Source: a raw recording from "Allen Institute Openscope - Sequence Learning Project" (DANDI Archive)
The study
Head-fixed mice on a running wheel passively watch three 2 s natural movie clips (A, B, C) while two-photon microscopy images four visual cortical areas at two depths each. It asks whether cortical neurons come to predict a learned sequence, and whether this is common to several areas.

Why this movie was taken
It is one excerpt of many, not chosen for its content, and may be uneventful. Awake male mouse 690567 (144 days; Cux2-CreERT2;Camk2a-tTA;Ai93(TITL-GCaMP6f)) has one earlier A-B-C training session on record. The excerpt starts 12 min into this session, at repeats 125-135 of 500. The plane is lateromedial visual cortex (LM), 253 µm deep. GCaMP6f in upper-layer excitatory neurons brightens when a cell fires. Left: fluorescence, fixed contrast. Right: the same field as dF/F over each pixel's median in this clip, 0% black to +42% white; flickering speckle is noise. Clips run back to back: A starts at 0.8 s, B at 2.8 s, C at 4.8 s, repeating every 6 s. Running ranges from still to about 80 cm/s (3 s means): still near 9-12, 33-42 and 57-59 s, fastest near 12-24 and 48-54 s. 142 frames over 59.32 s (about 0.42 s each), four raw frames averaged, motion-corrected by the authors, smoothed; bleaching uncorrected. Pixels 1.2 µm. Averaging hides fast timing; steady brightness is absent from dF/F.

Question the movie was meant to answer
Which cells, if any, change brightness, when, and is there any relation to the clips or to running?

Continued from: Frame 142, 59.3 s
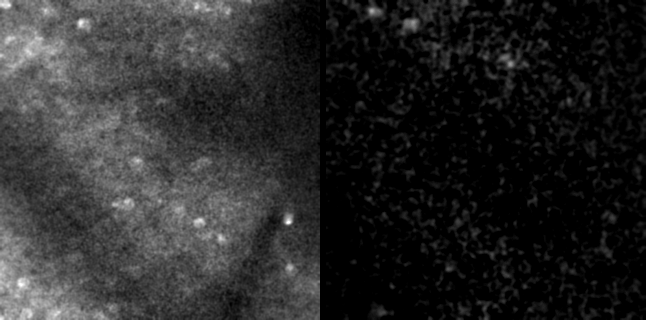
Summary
Upper-layer LM excitatory neurons fire sparsely, with active cells changing from clip to clip. Spikes admit calcium, GCaMP6f brightens, and calcium removal and unbinding then let it fade. Two cells are active at 0.0 s. An upper-central soma brightens at the start of B again and again. Touching neighbours fire separately, the left in B (2.9-4.6 and 39.5-42.5 s), the right around the C-to-A change (7.1-8.8 and 30.7-32.4 s). The strongest events are probably spike bursts: a left ring-shaped cell at 17.2 s with visible processes, active again at 47.5 s; a cell near the left edge at 33.2 s; and an upper-left cell saturated from 47.5 to 50.1 s. Groups brighten early in C near 17 and 47 s and share at least five positions. Near-silence separates events, for instance late in A before 57 s. The diffuse signal rises and falls with the clips by a similar amount in vessel shadows and tissue, so most of it is probably screen light, not network activity. Resting structure stays steady, so focus is at most a small contributor.

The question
Partly answered, with a positive result for a few cells. The upper-central soma brightens within about 0.4 s of the start of B in seven of ten presentations (2.9, 15.1, 21.0, 39.1, 45.0, 50.9 and 57.2 s), both still and running, with only one weaker response elsewhere (13.0 s). A soma by the lower-right vessel shadow fires about 0.7-1.1 s into four of ten As (13.9, 19.8, 43.8, 49.6 s) and at no other time. A ring-shaped central soma fires 1.5-1.6 s into four of nine full Cs (6.3, 24.4, 30.3, 48.4 s). These repeats exceed chance when clip timing is shuffled. Most other cells show no dependable phase. More cells are active during running, about three at once against one when still, a moderate association (r about 0.56) resting on 20 speed values; strong firing also occurs in stillness (10.5, 39.5-40.8 s). Missed responses need not be silent trials, because most one- and two-spike events go undetected in this line under typical population imaging (PMC8060029). A fixed order in one excerpt cannot test sequence prediction.

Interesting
The B-onset soma could respond to the image change or to an expected B. No rise precedes B, which favours sensory drive. The recurrence is secure; the cause is not. Comparing expected with unexpected B, over all repeats, would test it.

Reliable timing with variable gain appears in the A and late-C cells: when they fire, the phase hardly moves, but they often fail. Mouse V1 responses to repeated natural movies likewise consist of precisely timed episodes of unstable gain across weeks (PMC8397750). I am moderately confident here, since few repeats are available. All 500 repeats, matched for running, would test whether running sets the gain.

Touching neurons fired apart and each repeated its own phase once (left 2.9-4.6 and 39.5-42.5 s; right 7.1-8.8 and 30.7-32.4 s). Neighbours may receive different inputs. The separation is secure, different tuning less so with two strong events each.

Some bursts lit thin processes as well as the soma (17.2, 47.5 s), and these faded first. This could reflect backpropagating spikes with faster dendritic clearance, with moderate confidence. Faster imaging of several planes would test it.

